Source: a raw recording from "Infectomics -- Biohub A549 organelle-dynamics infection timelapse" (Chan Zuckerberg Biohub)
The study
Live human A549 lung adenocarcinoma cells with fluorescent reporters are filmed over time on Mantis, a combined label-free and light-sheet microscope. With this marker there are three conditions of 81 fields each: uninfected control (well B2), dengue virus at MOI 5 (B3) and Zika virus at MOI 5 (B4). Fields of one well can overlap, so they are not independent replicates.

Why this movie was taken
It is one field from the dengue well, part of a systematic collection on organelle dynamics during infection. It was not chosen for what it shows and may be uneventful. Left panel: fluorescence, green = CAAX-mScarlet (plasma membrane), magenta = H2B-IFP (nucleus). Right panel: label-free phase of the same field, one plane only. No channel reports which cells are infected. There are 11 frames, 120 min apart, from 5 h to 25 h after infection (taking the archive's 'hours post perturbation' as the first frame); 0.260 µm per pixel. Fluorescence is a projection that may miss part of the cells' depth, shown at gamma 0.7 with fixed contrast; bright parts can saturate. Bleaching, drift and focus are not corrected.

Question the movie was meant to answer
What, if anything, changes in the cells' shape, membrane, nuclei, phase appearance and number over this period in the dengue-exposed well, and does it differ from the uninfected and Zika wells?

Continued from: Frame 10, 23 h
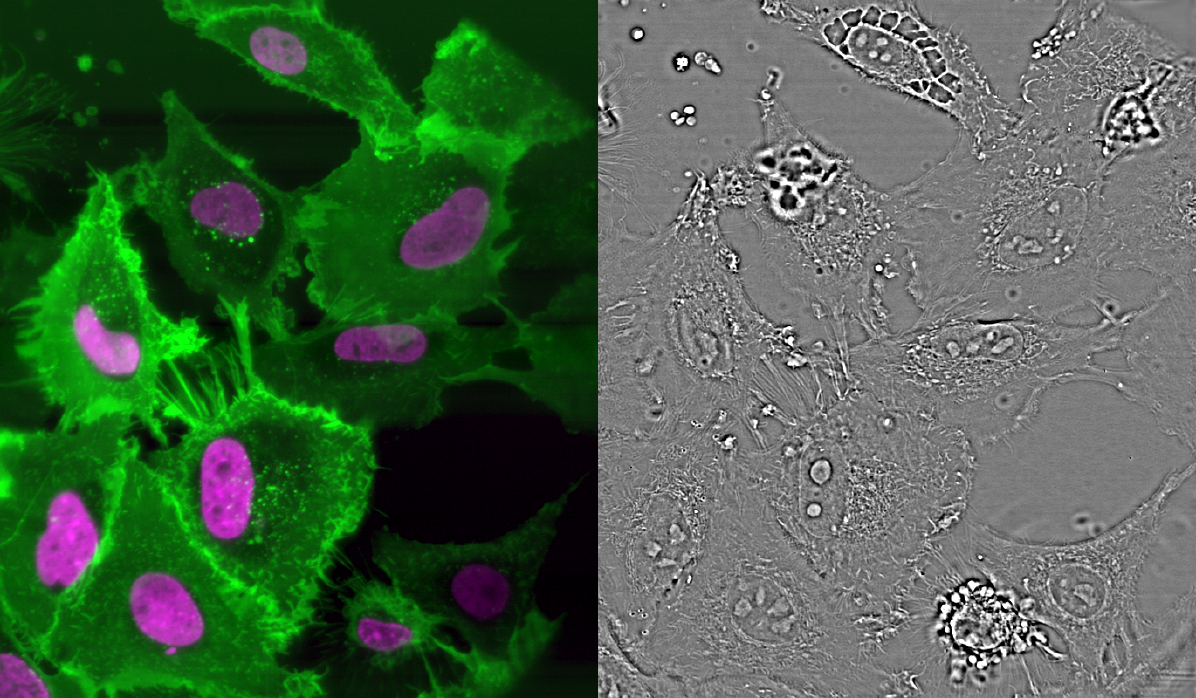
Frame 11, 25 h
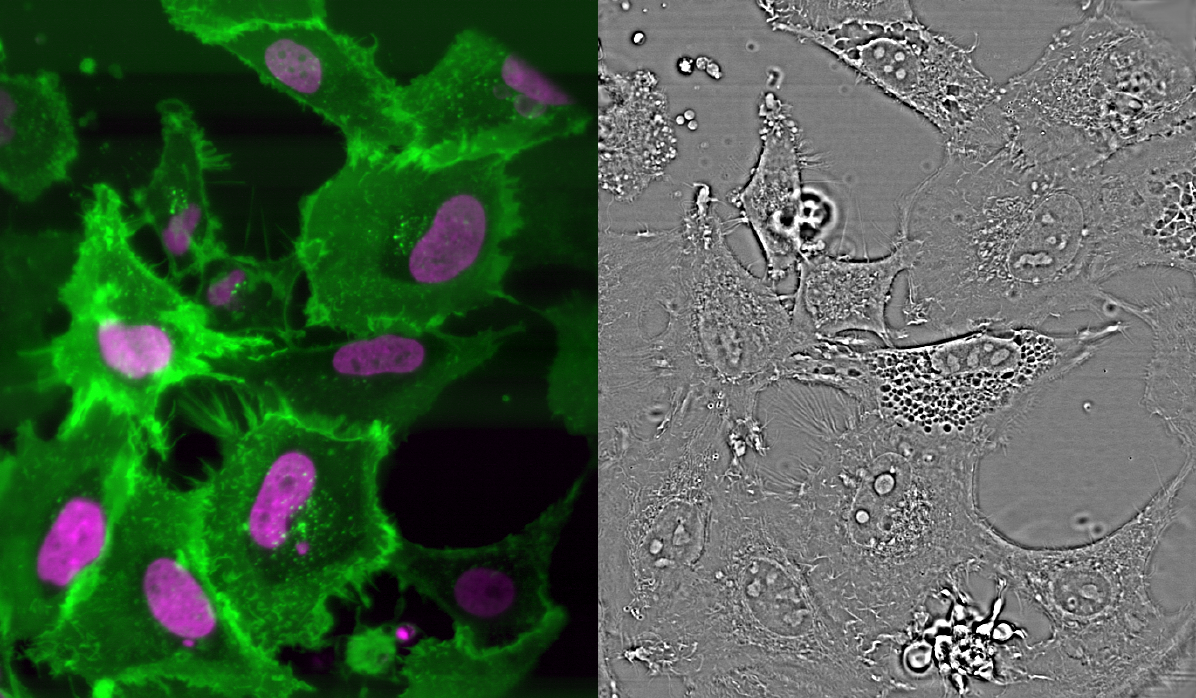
The cell beside the shrinking dead remains has probably divided. Its nucleus of about 200 µm² has given way to two small ones, about 70 and 40 µm², in separate, slender-edged cells, each with its own cluster of CAAX puncta. No mitotic figure was caught, and together they show only about half the parent's H2B signal, so chromatin out of the imaged depth or an unequal, damaged division is possible; two distinct cell bodies still argue against mere squeezing.

Vacuolation looks reversible and not tied to one cell. The top cell has lost most of its large compartments, while the spindle-shaped central cell has abruptly filled with vacuoles around an intact nucleus, as has one at the right edge. CAAX again does not outline them. Endosome swelling or ER dilation are guesses; a dengue link remains unreadable.

The bottom cell's death is now firmer: its nucleus has been replaced by a bright, compact H2B fragment about 4.5 µm wide, fitting apoptotic condensation. At upper right, the sheet's nucleus is now in view and the free refractile mass has gone. Coarse compartments and two dim, round H2B bodies lie beside it, so this cell may have engulfed the remains, as airway epithelial cells can (PMC7448217); nuclear buds are an alternative. The sheet cell's micronucleus has reappeared clearly.

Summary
A549 cells crawl by pushing out actin-driven ruffles, gripping the substrate and pulling in their rear. CAAX-mScarlet shows this as folded margins and trailing retraction fibres, and H2B-IFP shows nuclei being carried along and bent. From 5 to 13 h the cells migrated, spread and swapped neighbours. Two small nuclei at 7 h, enlarged by 9 h, were probably daughters of a division. A first cell then collapsed into blebs at 15 h and later shed vesicles, with H2B specks in its mass, which fits apoptosis. An upper-right cell collapsed by 17 h, and a neighbouring sheet probably crept beneath its remains and may have engulfed them by 25 h; H2B there is partly outside the fluorescence field. The first cell's grainy neighbour collapsed by 19 h. A bottom cell contracted at 23 h and held only a condensed H2B fragment at 25 h. Vacuoles filled the top cell at 21 h and largely cleared by 25 h, when the spindle-shaped cell filled. Most other cells stayed spread and motile, and another division was probable at 25 h.

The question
Partly. The dengue-exposed cells changed shape and contacts throughout, but ruffling and migration continued, so the plasma membrane did not change in one lasting direction. Nuclei mostly stayed intact, apart from reversible bending and the dying cells. Phase appearance changed most, through blebbing (15, 17, 19 and 23 h) and vacuolation (21–25 h). Cell number stayed near 10–12: about four probable deaths were offset by arrivals and probable divisions.

Comparison fields give hints only. A second dengue field showed at least three blebbed deaths at 23–25 h, some with fragmented H2B. Three uninfected fields showed one clear blebbed death, from 15 h, and one Zika field showed one, at 21 h. Foamy vacuoles were not seen in the three uninfected fields, the Zika field or the other dengue field. Nuclear H2B signal roughly halved here and in the uninfected fields, so that dimming is not a dengue effect and is probably bleaching. Death is therefore not unique to dengue; it looks commoner in these two dengue fields, but so few fields, at different densities and with infected cells unmarked, cannot establish a difference between wells.

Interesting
1. Vacuolation appeared in different cells at different times, around intact nuclei, and largely reversed in one. It could mean swollen endosomes or lysosomes, or dilated ER; CAAX does not outline the vacuoles. In other work, dengue-infected A549 cells show an ER-stress marker, phosphorylated eIF2α, at 24 h (PMC2045667), and Zika can cause ER-derived vacuoles (PMC6971992), but its absence from the second dengue field argues against a general dengue effect by 25 h. I am confident it occurred, but unsure of its origin or cause. Endosomal, lysosomal and ER markers with viral-antigen staining, compared across wells, would test this.

2. Coarse graininess preceded collapse in two neighbouring cells (13 h before 15 h; 13 and 17 h before 19 h). In an uninfected field, however, similarly granular cells stayed attached to 25 h, so graininess alone is a weak predictor of death. Faster imaging with a caspase reporter, scored blind, would test it.

3. The sheet cell's nucleus narrowed at 15 h, split into two lobes at 21 h and was one oval by 23 h, with one large and one small nucleolus present from 19 h onward, so reversible squeezing is much likelier than mitosis. A probable micronucleus reappeared repeatedly; whether it is the same one is less certain. Full-depth imaging with lamin and cGAS reporters could test lobe continuity and micronuclear rupture, and myosin inhibition could test the force.

